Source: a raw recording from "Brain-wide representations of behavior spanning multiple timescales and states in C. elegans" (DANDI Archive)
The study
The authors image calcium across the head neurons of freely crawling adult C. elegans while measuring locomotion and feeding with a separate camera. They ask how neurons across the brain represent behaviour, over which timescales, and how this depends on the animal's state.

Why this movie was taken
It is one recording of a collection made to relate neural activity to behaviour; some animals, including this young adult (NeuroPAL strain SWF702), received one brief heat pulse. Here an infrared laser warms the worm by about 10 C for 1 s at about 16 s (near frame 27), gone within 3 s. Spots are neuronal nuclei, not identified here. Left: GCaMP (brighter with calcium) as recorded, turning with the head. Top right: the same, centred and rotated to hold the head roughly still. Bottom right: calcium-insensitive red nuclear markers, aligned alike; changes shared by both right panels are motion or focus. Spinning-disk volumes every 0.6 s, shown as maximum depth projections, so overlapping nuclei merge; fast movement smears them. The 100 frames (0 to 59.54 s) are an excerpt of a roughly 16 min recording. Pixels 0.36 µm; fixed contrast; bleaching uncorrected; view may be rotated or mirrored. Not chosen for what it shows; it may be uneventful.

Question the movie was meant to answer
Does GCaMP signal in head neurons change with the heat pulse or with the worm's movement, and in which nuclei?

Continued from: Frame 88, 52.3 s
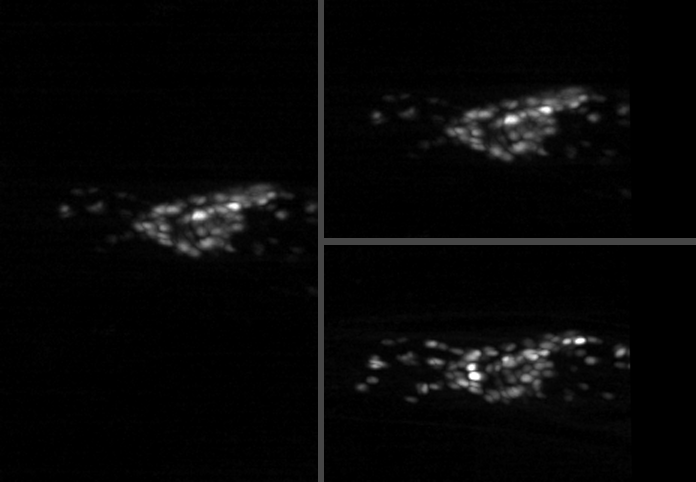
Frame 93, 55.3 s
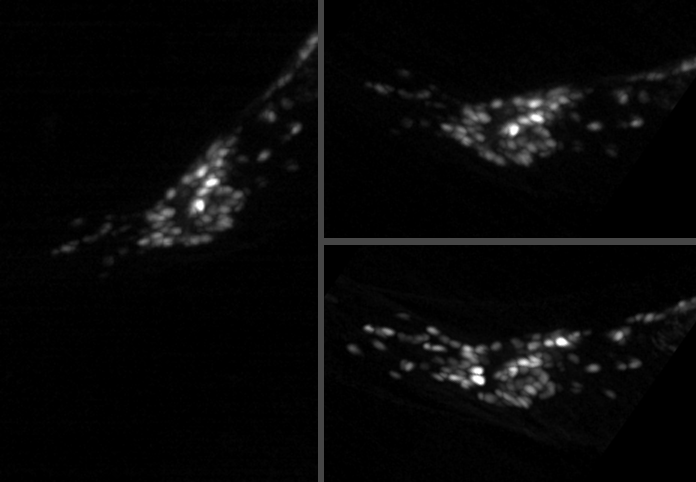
The worm holds the reversal-associated pattern while a new ventral bend passes through its neck, so bending within a reversal does not set the pattern. At 52.9 s the neck is turned dorsally with the head nearly straight. The neck then straightens by 53.5 s as the nose tips ventrally, and goes on bending ventrally after 54.1 s, so by 55.3 s head and neck form a shallow ventral C with the nerve cord on its concave side. Nose and neck change together rather than nose first, and tracked velocity stays backward at about 0.07 mm/s, so this is one wave of backward crawling rather than a forward bend or a turn.

The front neuron behind the ring and its partner stay the brightest in GCaMP in sharp volumes from 52.9 s, so their calcium persists through opposite neck curvatures. A third nucleus nearer the ventral edge stands out by 55.3 s, echoing 13 to 14 s of the first reversal, though ventral crowding may contribute. The dorsal neurons and posterior pair remain unremarkable, so the switch that accompanied the return to forward crawling at 20 to 24 s and 40 to 44 s does not occur.

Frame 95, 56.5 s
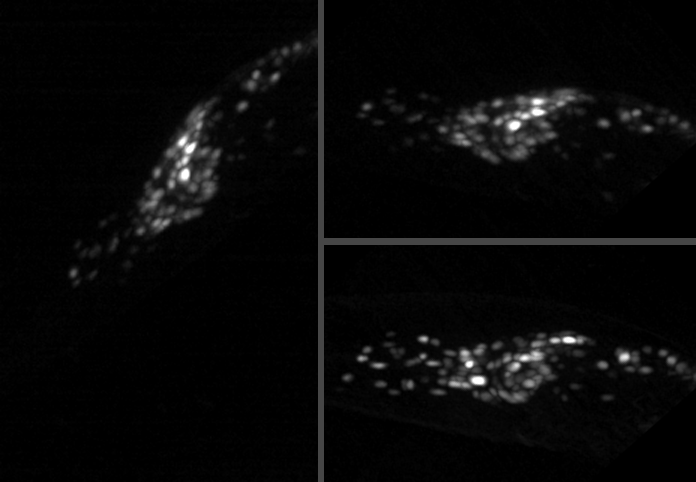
The worm undoes its ventral C within about 1.2 s, and a dorsal bend enters the neck as the same reversal continues. By 55.9 s the nerve cord behind the ganglia has flattened while the nose keeps some ventral bend. By 56.5 s the far cord curves dorsally and the head is nearly straight. The neck changes more and sooner than the nose, the body-first order of backward crawling seen at 10 s and 15 to 16 s, and tracking shows backing since 48.7 s. The ventral C before it was therefore not a turn ending the reversal.

The front neuron behind the ring and its partner keep high GCaMP throughout, at the top of the display range. The third nucleus near the ventral edge also stays bright as the ventral side changes from concave to convex, so crowding is now a weaker explanation and shared high calcium more likely. The dorsal neurons and the hinder posterior neuron remain unremarkable, so no switch of activity state is visible.

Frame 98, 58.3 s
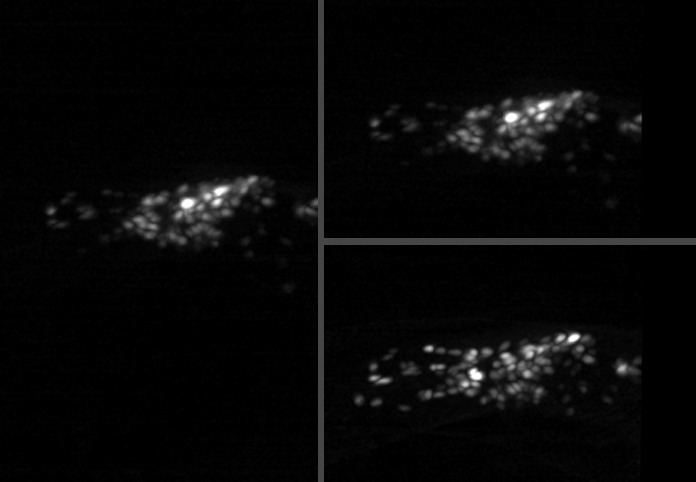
The worm carries its dorsal neck bend up to the back of the ganglia as the reversal continues. The angle between ganglia and nerve cord is sharp by 57.1 s and holds through 58.3 s, with the cord dropping dorsally just behind the dense ventral row, while the head itself changes curvature little. This extends the body-first order seen at 56.5 s and agrees with the backward velocity. The dorsal ganglion is sheared and spread in both channels, as tissue deformation would produce.

The front neuron behind the ring stays the brightest in GCaMP and its calcium is sustained; it sits at the top of the display range, so a further rise could not be seen. The partner and the ventral-edge nucleus blend together at 57.7 s; when they separate their brightness is similar, and overlap prevents finer comparison. The hinder posterior neuron remains modest in GCaMP and no dorsal neuron stands out, so the reversal state persists without another pulse.

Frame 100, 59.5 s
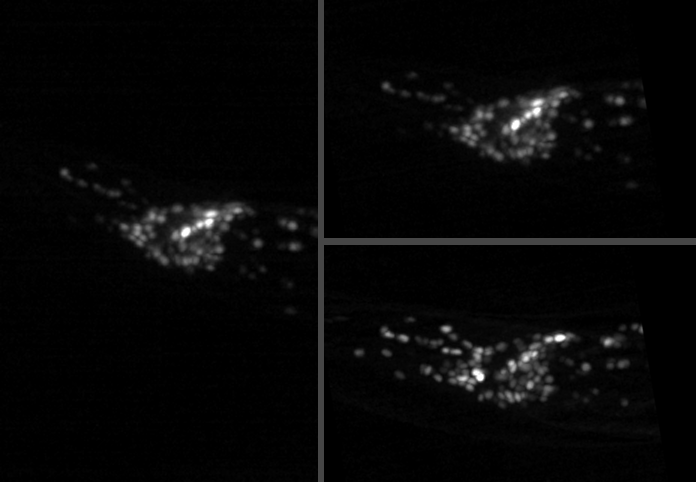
The worm replaces its dorsal neck bend with the start of a new ventral bend, still reversing, and the reversal pattern persists. From 58.3 to 59.5 s the nose nuclei swing ventrally and draw into a file, while those behind the ganglia return from their dorsal bend to a straight line. Both ends move together, so posture alone would not reveal direction here, but tracked velocity stays backward at about 0.06 mm/s to the end.

The front neuron behind the ring, its partner and the ventral-edge nucleus all stay bright in GCaMP, and the last two separate clearly by 58.9 s. Red also crowds along this row, limiting finer comparison. The hinder posterior neuron stays modest and no dorsal neuron stands out.

The excerpt therefore ends within its third reversal, without another switch. These states recur before and after heating, change when the worm changes direction and outlast single bends, so they probably reflect ongoing movement drive more than the pulse.

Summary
The worm's head neurons alternate between two sets of active cells, and the exchanges fall at its changes of direction. Tracking of the whole animal shows reversals at 2.4 to 19.8 s, 33.1 to 40.3 s and 48.7 to 59.5 s. At 0 s, while it crawled forward, a dorsal-edge neuron beside the nerve ring and two posterior ventral-row neurons had bright GCaMP. They faded within about four seconds of the first reversal's start. A partner neuron in the row behind the ring rose from about 6 s, and with the front neuron of that row, already fairly bright, dominated by 10 to 12 s. Both stayed bright through opposite neck bends and into the heat pulse.

At 16.8 s the worm jerked backward, probably a nociceptive addition to a reversal already 14 s old. Backing ended at 19.8 s. The partner then faded, and the dorsal-edge and posterior ventral neurons rose from 21 to 24 s, joined near 26 s by a second dorsal neuron. This set lasted through a pause until about 33 s. The front neuron returned with the second reversal, the dorsal and posterior set with the forward run and pause from 40 to 48.7 s, and the front set with the third reversal to the end. Mutual inhibition between forward and reversal circuits, proposed in models [PMC12768384], could produce such exchanges.

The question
The movie answers it partly. Heat was followed by an abrupt jerk (16.2 to 16.8 s), but no nucleus showed a calcium rise attributable to heat. The front-row neurons were already active and at the top of the display range, so a further rise in them could be hidden. The dimming at 16.8 s was mostly not blur: GCaMP fell by nearly half while red fell about 11 percent, and GCaMP stayed roughly 10 percent low for two seconds or so in sharp volumes. Three other heated worms also dimmed at a comparable time, so warming probably weakens the sensor itself. Those three each began a reversal at 16.9 to 18.0 s; this worm was already reversing, so the pulse did not start its reversal, though it may have helped time its end.

Movement direction matches activity better than heat or bending. The partner rises in all three reversals and falls after the two that end; the posterior ventral and dorsal neurons do the opposite and stay high while the worm pauses. One pulse, overlapping nuclei and no identities limit the answer.

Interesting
1. The two sets exchange at five changes of direction, two before or just after the pulse and three long after it. Some cells overlap for a second or two (33 to 36 s, 49 to 51 s), but slow nuclear GCaMP would blur a sharp switch, and at 43 to 49 s the front site is covered by a red-rich nucleus. I am confident of the alternation, less of the overlap. Traces from tracked, NeuroPAL-identified nuclei aligned to velocity would test it, as would silencing AVA.

2. Different dorsal neurons lead the two returns to forward crawling: the one beside the ring at 21 s, the one behind it at 40.3 s, before the fast ventral head swing. They might help start forward movement or shape the turn; RID, active in forward movement [PMC5120884], is only a candidate for one of them. Confidence is moderate that they are two cells and low for their roles. Identification, averaging many events and optogenetic silencing could test it.

3. The front set persists through the ventral bends of 14.4 s and 55.3 s, both made while reversing, whereas the ventral swings at 22 s and 42 s accompany a switch. Similar postures thus serve different movement states. Confidence is good for the dissociation in this animal. Comparing many matched bends by crawling direction would generalise it.

